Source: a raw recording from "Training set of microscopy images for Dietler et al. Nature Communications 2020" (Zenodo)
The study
The authors collected phase-contrast images of live budding yeast (Saccharomyces cerevisiae, W303 background) to train YeaZ, a neural network for segmenting yeast cells. Per the paper's general methods, cells grew in CellASIC microfluidic chips in synthetic complete medium with glucose, galactose or raffinose, and were imaged with a 60x objective and an Orca-Flash4.0 camera.

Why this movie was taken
It is one of many training recordings, not a designed comparison, and has no designated control. The collection includes normally growing, cell-cycle-arrested mutant and DNA-damaged cells; which kind this is, its sugar, and any treatment or stimulus time are not recorded. There is one greyscale phase-contrast channel and one panel. Bright rims around cells are phase halos, not fluorescence; there is no molecular marker. The field is the authors' crop of a larger image (inferred from the file name), 400 x 350 pixels at about 0.108 µm per pixel (inferred). There are 5 frames, inferred to be in time order; the interval, its evenness and the real start and end times are unknown, so rates cannot be measured. Contrast is fixed across frames, with no registration. The recording was not chosen for any event and may be uneventful.
Question the movie can be used to ask: what, if anything, changes in the number, size, shape, position or internal appearance of the cells across the five frames, and where?

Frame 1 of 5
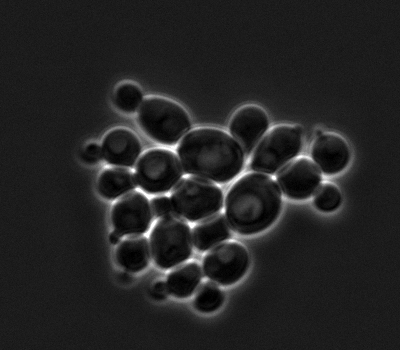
This is a microcolony of budding yeast, probably descended from one or a few founders, lying essentially as a single layer in the chip. Each cell is a wall-bound, turgor-inflated body that divides asymmetrically: after commitment in G1, polarized secretion builds a bud at one cortical site, the bud takes nearly all the new growth and receives a nucleus, and septation then frees a smaller daughter that must usually enlarge before budding itself.

Around twenty larger cell bodies are present, and budding looks asynchronous. Tiny buds sit on several edge cells, including two facing each other across a gap on the colony's far flank, while the elongated cell at the upper edge carries a much larger bud or newly separated daughter; phase contrast cannot tell which. That spread of bud sizes argues against a uniform arrest at one stage, though a single frame cannot prove growth. Interior cells are flattened against neighbours, whereas free edges stay round. The paler round bodies in the larger cells are probably vacuoles, less refractile than the dense cytoplasm; nuclei cannot be identified.

The coming frames can test whether small buds enlarge, new ones emerge, and growth pushes neighbours outward. Sugar and treatment remain unknown.

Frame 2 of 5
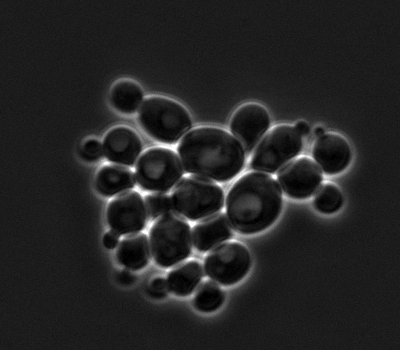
The colony is growing, mostly through its buds. The two facing buds on the far flank have become clearer knobs, the one on the elongated mother gaining most. The bud on the outer cell near the lower left and the large one at the upper edge have also enlarged, while their mothers barely change size. This fits polarized secretion, known from other work: actin cables carry wall and membrane vesicles into the bud. Small and large buds enlarge together, so these cells are past G1 commitment and at different stages; no clearly new bud or separation appears.

Inside the colony, a small body against a larger cell, probably its bud, lengthens into a narrow gap. The neighbour facing it shifts outward by roughly half a micrometre, probably pushed by turgor-driven expansion, although movement of adjacent cells could contribute. Pale, probably vacuolar regions change modestly in several cells, which could be vacuole remodelling or a slight focus change.

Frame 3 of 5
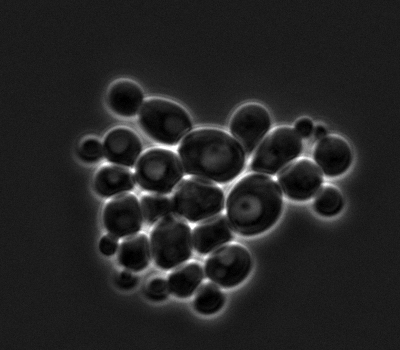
Bud growth still drives the colony, and inside it that growth is now rearranging neighbours. The small interior body, probably a bud, has broadened to fill its gap and taken on flattened faces where it meets other cells. The outer cell it presses on shifts outward by another 0.4–0.5 µm, carrying its own enlarging bud, while the cell just below does not follow. That local displacement strengthens the pushing explanation over colony drift: turgor expands newly made, yielding wall until contacts redirect it.

On the far flank, the elongated cell's bud has become a distinct sphere and its facing bud has also grown, nearly closing the gap between them; both mothers stay about the same size. I see no definite new bud or separation.

In the large upper-central cell, the irregular pale region becomes rounder, through vacuole reshaping or a focus shift. In the big cell below it, a dark spot that lay near one rim of the pale body in the first two frames now sits at its centre, nearly 1 µm away, while the pale body itself keeps its size. That is probably a dense granule drifting inside or against a stable vacuole, rather than fusion; a granule at another depth is also possible.

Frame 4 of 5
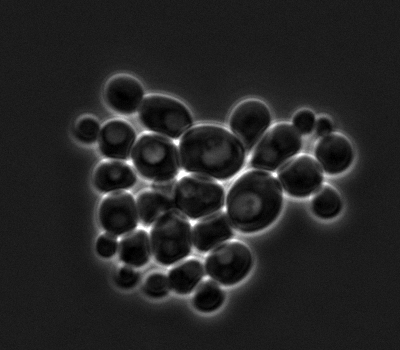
Growth inside the packed colony has now broken its local arrangement. The pale-vacuoled cell above the small interior body moves outward by about 1.1 µm beyond a shared stage-like shift of about 0.4 µm, closes the space to its upper neighbours and flattens against them. The smaller cell beside it is pushed aside by about 0.7 µm, and its bud swings around it. The interior body has enlarged by roughly half in outline area and still presses the outer cell sideways. A faint second body now sits in the opened gap, partly overlapping the displaced cell. It is already about 2 µm across with no clear trace before, whereas visible buds here gain only about 0.3–0.5 µm in width between frames. It was therefore probably growing hidden above or below its neighbours and is now entering the focal plane, helping to push. A slip of contacts under compression could add to the step, but nothing here measures force.

On the far flank, both facing buds keep growing and now meet; the smaller one is deflected and the two mothers move apart by about 0.25 µm, as expected if the buds wedge them. The lower bud or daughter there starts to swing around its neighbour, by about 0.6 µm. The upper-central cell's pale region is irregular again, so its earlier rounding was not lasting vacuole fusion.

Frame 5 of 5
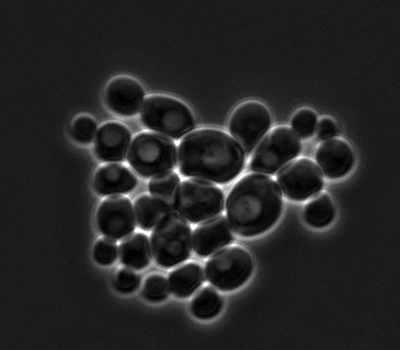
A growing second body is now wedging the packed colony apart. The faint body beneath the pale-vacuoled cell has become a distinct, roughly 3 µm body. That cell moves outward by about another 0.7 µm relative to the colony's shared shift, pushing its smaller neighbour and that neighbour's bud further toward the edge. Continued displacement beside an enlarging body favours direct, turgor-driven pushing. The body tapers toward a junction of several cells, so its mother is unclear. Its large size so soon after it came into view makes fresh bud emergence unlikely; it is probably a bud or daughter that grew out of the focal plane and is now being squeezed into it.

On the far flank, the touching buds each widen by another 0.3–0.4 µm, about their earlier pace, and the smaller is deflected further. The large bud or daughter at the upper edge, by contrast, has almost stopped, gaining under 0.1 µm, as if its bud growth is ending. The lower far-flank bud or daughter swings about another 1 µm around its neighbour and tapers toward the contact, and a similar body at the colony's lower tip tapers and draws about 0.25 µm away from its neighbour. Both suggest flexible or already divided connections, though septation is not visible. Growth at several bud stages still argues against a uniform arrest.

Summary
A budding yeast colony expands by directing secretion and wall building into buds, while turgor stretches the new wall and contacts limit where cells can go. In frame 1, buds of several sizes coexist. Across frames 1–5, the bud or daughter at the upper edge widens from about 3 to 4 µm, nearly stopping in the last interval, and the two tiny buds facing each other on the far flank reach roughly 2 and 2.7 µm, while their mothers do not enlarge. Those buds meet by frame 4; the smaller is deflected and their mothers end about 0.5 µm further apart.

Inside the colony, a small body, probably a bud, fills its gap in frames 2–3, flattens against neighbours and displaces an outer cell, which moves about 1.8 µm in all by frame 5. In frame 4 a second body, already about 2 µm wide, appears beneath the pale-vacuoled cell and becomes distinct in frame 5. That cell moves outward by about 1.8 µm over frames 4–5 and displaces its smaller neighbour and that neighbour's bud. Growth-driven pushing is the best explanation, though forces were not measured. Pale, probably vacuolar regions vary without a lasting trend. Real times are unknown.

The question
The movie answers the question partly. Size changes are clear: buds at several stages enlarge through frames 1–5, while most large cells barely do; a few mid-sized bodies gain 0.3–0.5 µm in width. Position and shape changes are also clear, concentrated around the interior bodies in frames 2–5 and on the far flank in frames 4–5. The shift shared by all cells also occurs in a second colony from the same position, so it belongs to the stage. Number is less certain: one more body is visible at the end, but its size on appearance means it was probably a hidden bud or daughter coming into focus rather than a new one. No division can be confirmed, because septation is not visible. Internal changes are ambiguous with focus, although a dark spot, probably a granule, changes position within one stable vacuole. A uniform arrest is unlikely, but sugar, treatment, genotype and growth rate remain undetermined.

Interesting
The large round cell beside the colony's lower notch, about 6 µm wide, shows no identifiable growing bud in any frame, nor does the equally large upper-central cell, while smaller cells bud. They could be older mothers, in a long G1, or delayed by damage; a hidden bud is possible, and the growing body wedged against the upper-central cell could be its bud or daughter. I am moderately sure of the observation, but not its cause. Longer z-stack imaging with Whi5 and Rad52 reporters and bud-scar staining would help.

Two neighbours on the far flank bud toward the same gap and their buds collide. This could be inherited bud-site polarity or chance. The collision is clear, the cause unknown. Calcofluor scar staining and lineage tracking, with bud-site mutants, would test it.

The lower far-flank bud or daughter swings about 0.6 µm in frame 4 and another 1 µm in frame 5 with little enlargement, and a similar body at the colony's lower tip draws slightly away from its neighbour in frame 5. Either may have finished cytokinesis while remaining attached by residual wall, which chitinase Cts1 and glucanases normally digest [PMC4884668]. I am confident of the movements, but only weakly of that interpretation. Myo1 and septin reporters, with chitinase (Cts1) mutants, could separate these steps.

